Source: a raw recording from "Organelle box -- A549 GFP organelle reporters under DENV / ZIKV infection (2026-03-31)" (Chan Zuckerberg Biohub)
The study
Live A549 human lung adenocarcinoma cells, each well carrying one GFP-tagged organelle marker, are imaged in 3D every 6 h by spinning-disk confocal, uninfected or after Dengue or Zika virus was added. With this marker there are 9 Zika fields (well D6), 9 Dengue fields (C6) and 17 uninfected fields (A6, B6).

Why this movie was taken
It is one field of the Zika well in a systematic collection comparing organelles across conditions; it was not chosen for what it shows and may be uneventful. Left: GFP-RAB11A (recycling endosomes), a maximum projection that may not span the whole cell depth, reduced in size, gamma 0.7, fixed contrast, brightest parts may saturate. Right: label-free phase, one plane. 0.352 µm per pixel. Only 4 frames, at 0, 6, 12 and 18 h after the first; filming began a few hours after virus addition, exact delay and dose not given. No channel reports which cells are infected. Cells can move, divide or detach unseen between frames. Bleaching, drift and focus are uncorrected. Fields of one well may overlap and are not independent replicates.

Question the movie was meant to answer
Do the distribution and brightness of GFP-RAB11A, and the shape and number of cells, change over 18 h in the Zika well, and does any change differ from uninfected wells?

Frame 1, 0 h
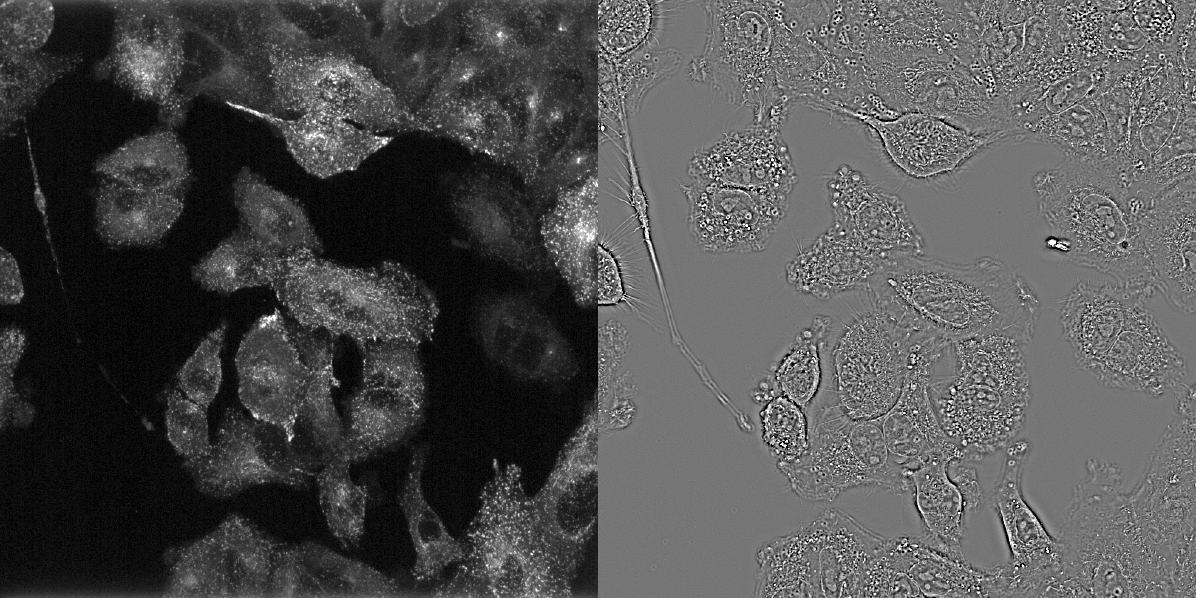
These A549 cells run a recycling loop: endocytosed receptors and membrane pass from early endosomes into RAB11A-positive carriers, and GTP-bound RAB11A recruits motors and tethers that return the cargo to the surface. In many cell types these carriers cluster around the centrosome as well as spreading outward along microtubules. Zika virus enters by endocytosis and replicates on remodelled ER membranes, and RAB11 has been implicated in the late trafficking of some flaviviruses, so the experiment asks whether infection redistributes this compartment or harms the cells.

At this first time point the recycling system looks dispersed and intact. Most cells hold many small RAB11A puncta throughout the cytoplasm, several add a brighter patch near the nucleus that is probably the pericentriolar recycling compartment, and some concentrate signal along free edges and at protrusion tips. A long, thin process at the left also carries RAB11A. Marker level differs greatly between neighbours: two flat, spread cells beside the gap are very dim, more likely from uneven expression or cell height than from infection, which nothing here reports. The cells form subconfluent islands, mostly spread and granular, with a few compact or rounded ones, some bearing fine retraction fibres. Virus is already present, so this is not a pre-infection baseline.

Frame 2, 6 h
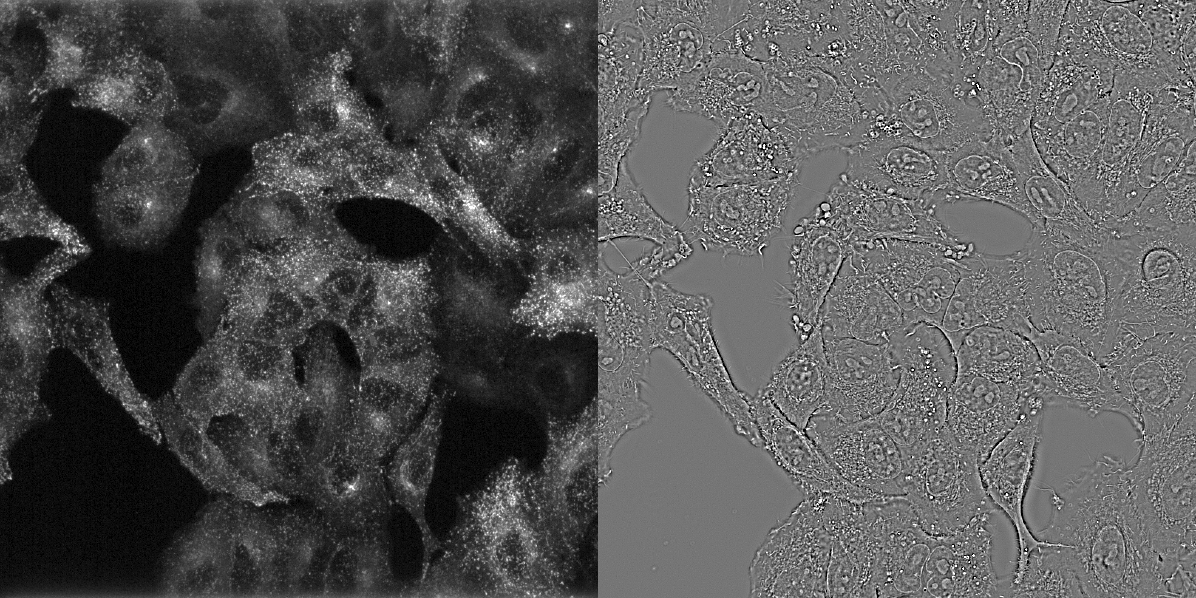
The A549 cells are spreading and closing ranks, as an uninjured epithelial line does when it has free surface. The central island has joined the upper sheet and its right-hand neighbours, leaving a small oval opening where a broad gap lay. Lamellipodial crawling and flattening probably drive this; division may contribute, but no mitosis is caught. Several formerly compact cells are no longer recognisable as such, and flatter cells now show clear nuclei and nucleoli. At the left, a spindle-shaped cell bridges to the island where the long process ran; it may have followed that process, but six hours is too long to prove identity.

RAB11A carriers remain mostly dispersed puncta, with juxtanuclear patches in some cells, so recycling compartments have spread with the cells without obvious collapse. The dim cells stay dim beside bright neighbours, favouring a lasting expression difference, though thinness may contribute. A few cells carry clustered round blebs, but there is no widespread cell loss or infection-specific change.

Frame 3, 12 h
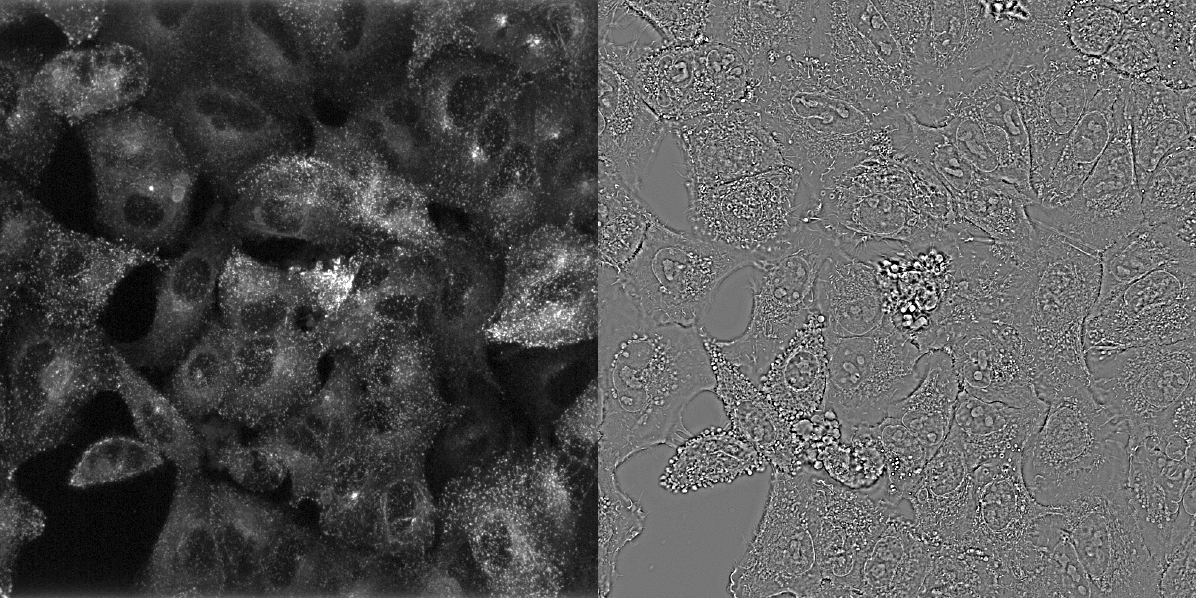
Two processes now run together: the A549 sheet keeps closing its gaps while a few cells bleb and probably die. Cells have spread over the oval opening and most free space, so bare substrate falls from about 17% to 6% of the field; one sizeable gap of roughly 1,800 µm² stays open at the lower left. Beside it a compact cell with a beaded margin carries RAB11A along its free edge.

A tight cluster of round blebs, about 20 µm across, lies on the central island, others at its lower left and the top edge. Apoptosis is likely but unconfirmed, and the central cluster may be an island cell or a detached one that settled there. It overlaps an intense RAB11A clump, probably membrane stacked by rounding; the lower-left cluster is dim. Zika is not needed to explain this: in A549 cells an epidemic strain gave no detectable caspase-3 activation at 24 h (PMC6912272), although a historical strain kills somewhat earlier.

A new structure appears in the persistent cell pair at the left: smooth, sharply bounded RAB11A-positive bodies several micrometres long, unlike the puncta. They may be swollen or stacked recycling membrane. Elsewhere dispersed puncta and compact juxtanuclear foci persist; the island is only about 7% dimmer than at 6 h.

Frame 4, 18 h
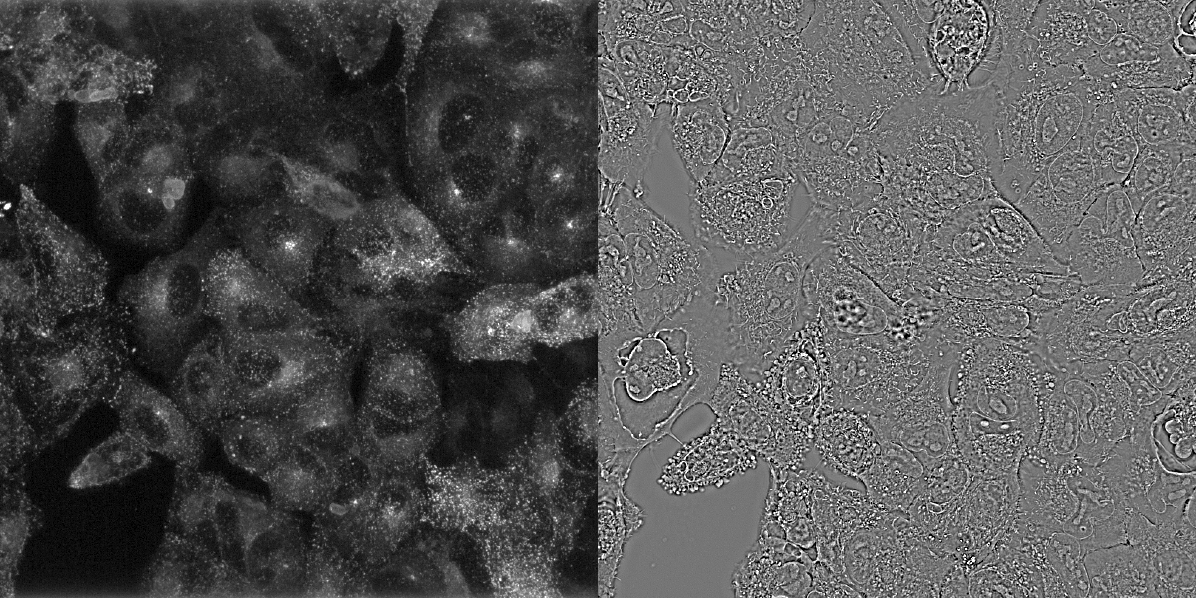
The A549 sheet has nearly stopped closing, with bare substrate still about 5% and the lower-left gap still open, while the bleb clusters clear. The central cluster and its intense RAB11A clump are gone; two smaller groups of vacuole-like bodies lie there, one overlapping the nucleus of an otherwise spread cell, neither bright in RAB11A. Neighbours may have engulfed fragments, or the pieces may rest on top. At the lower left the blebs have gone, leaving a compact granular cell. Rounded cells appear at the top and right edges.

At the left, a spread cell's perinuclear zone is now enclosed in a sharp, lobed outline. At 12 h its crescent nucleus and RAB11A patch occupied the same spot, so this is more likely its own centre bordered by swollen clear space, or by retraction, than a swallowed cell. Zika can cause ER-derived vacuolation (PMC6971992), but one unlabelled cell cannot show it here.

The clearest RAB11A change is in the smooth, bounded bodies. Those in the left-hand pair are larger and brighter, up to about 7 µm, and similar ones now appear in or beside a few other cells, several with matching phase outlines, as expected of vacuoles or folded membrane. Compact juxtanuclear foci remain about as common as before at the upper right, with a prominent one near the centre; puncta persist and the island dims by a further tenth or so.

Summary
RAB11A carriers return internalised membrane and receptors to the cell surface, and in many cells they gather at the centrosome as well as spreading outward on microtubules. At 0 h these A549 cells formed separate islands, with mostly dispersed puncta, juxtanuclear foci in some cells and RAB11A at free edges and protrusion tips. The cells spread and joined, probably by lamellipodial crawling: bare substrate fell from about 32% of the field to 17% at 6 h and 6% at 12 h, then stayed near 5%. Bleb clusters, sparse at 6 h, were prominent at 12 h, consistent with apoptosis, and one overlapped an intense RAB11A clump. By 18 h that clump had gone, smaller vacuole-like groups lay in its place, and a few other cells had rounded or vacuolated. Puncta and juxtanuclear foci persisted throughout. New at 12 h, and more widespread at 18 h, were smooth, sharply bounded RAB11A-positive bodies several micrometres across. Most cells remained attached and spread.

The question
The movie answers partly, helped by two other Zika fields of this well and three uninfected fields from two wells. Spreading is not specific: cells also covered more substrate in all three uninfected fields. Nor are blebbing cells, which uninfected fields also contain. Juxtanuclear foci did not become commoner here, about five to eight at the upper right at every time, and uninfected cells have them too. Mean RAB11A signal over the cells fell by 4–19% from 0 to 18 h here, depending on how cells were outlined, and by 4–19% in the two other Zika fields, while the uninfected fields ranged from −4% to +8%. Bleaching alone should not separate the wells if exposure was equal, but expression, thickness or virus could. The smooth RAB11A bodies were seen at 12 or 18 h in all three Zika fields and not recognised in the uninfected ones. This is a candidate difference, judged by eye and unblinded, in one infected well whose fields may overlap. Infection is unreported, there is no pre-infection baseline, and cell number was not counted.

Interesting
1. Smooth RAB11A bodies, often with matching phase outlines, appear from 12 h in this field and in two other fields of the Zika well. They could be swollen recycling endosomes, membrane folds between cells, engulfed fragments or virus-altered membrane. Confident they are real, unsure what they are, low confidence that virus causes them. Test by blinded scoring of all Zika, Dengue and uninfected fields, with z-sections, LAMP1, an ER marker and Zika NS3 or envelope staining.

2. RAB11A signal per cell area drifts down in the three Zika fields but holds or rises in the three uninfected ones. Moderate confidence in the pattern, low in the cause. Test by segmenting cells in all fields and wells, with equal exposure checked and infected cells stained, and by blotting RAB11A.

3. At 18 h a spread cell at the left has a sharply outlined body where its own nucleus and RAB11A patch lay at 12 h. Perinuclear vacuolation or retraction fits better than cell-in-cell invasion, but with low confidence. Large round vacuoles also occur in an uninfected cell, so vacuoles alone are not diagnostic. Test with imaging every few minutes, membrane dye, an ER marker and annexin V.

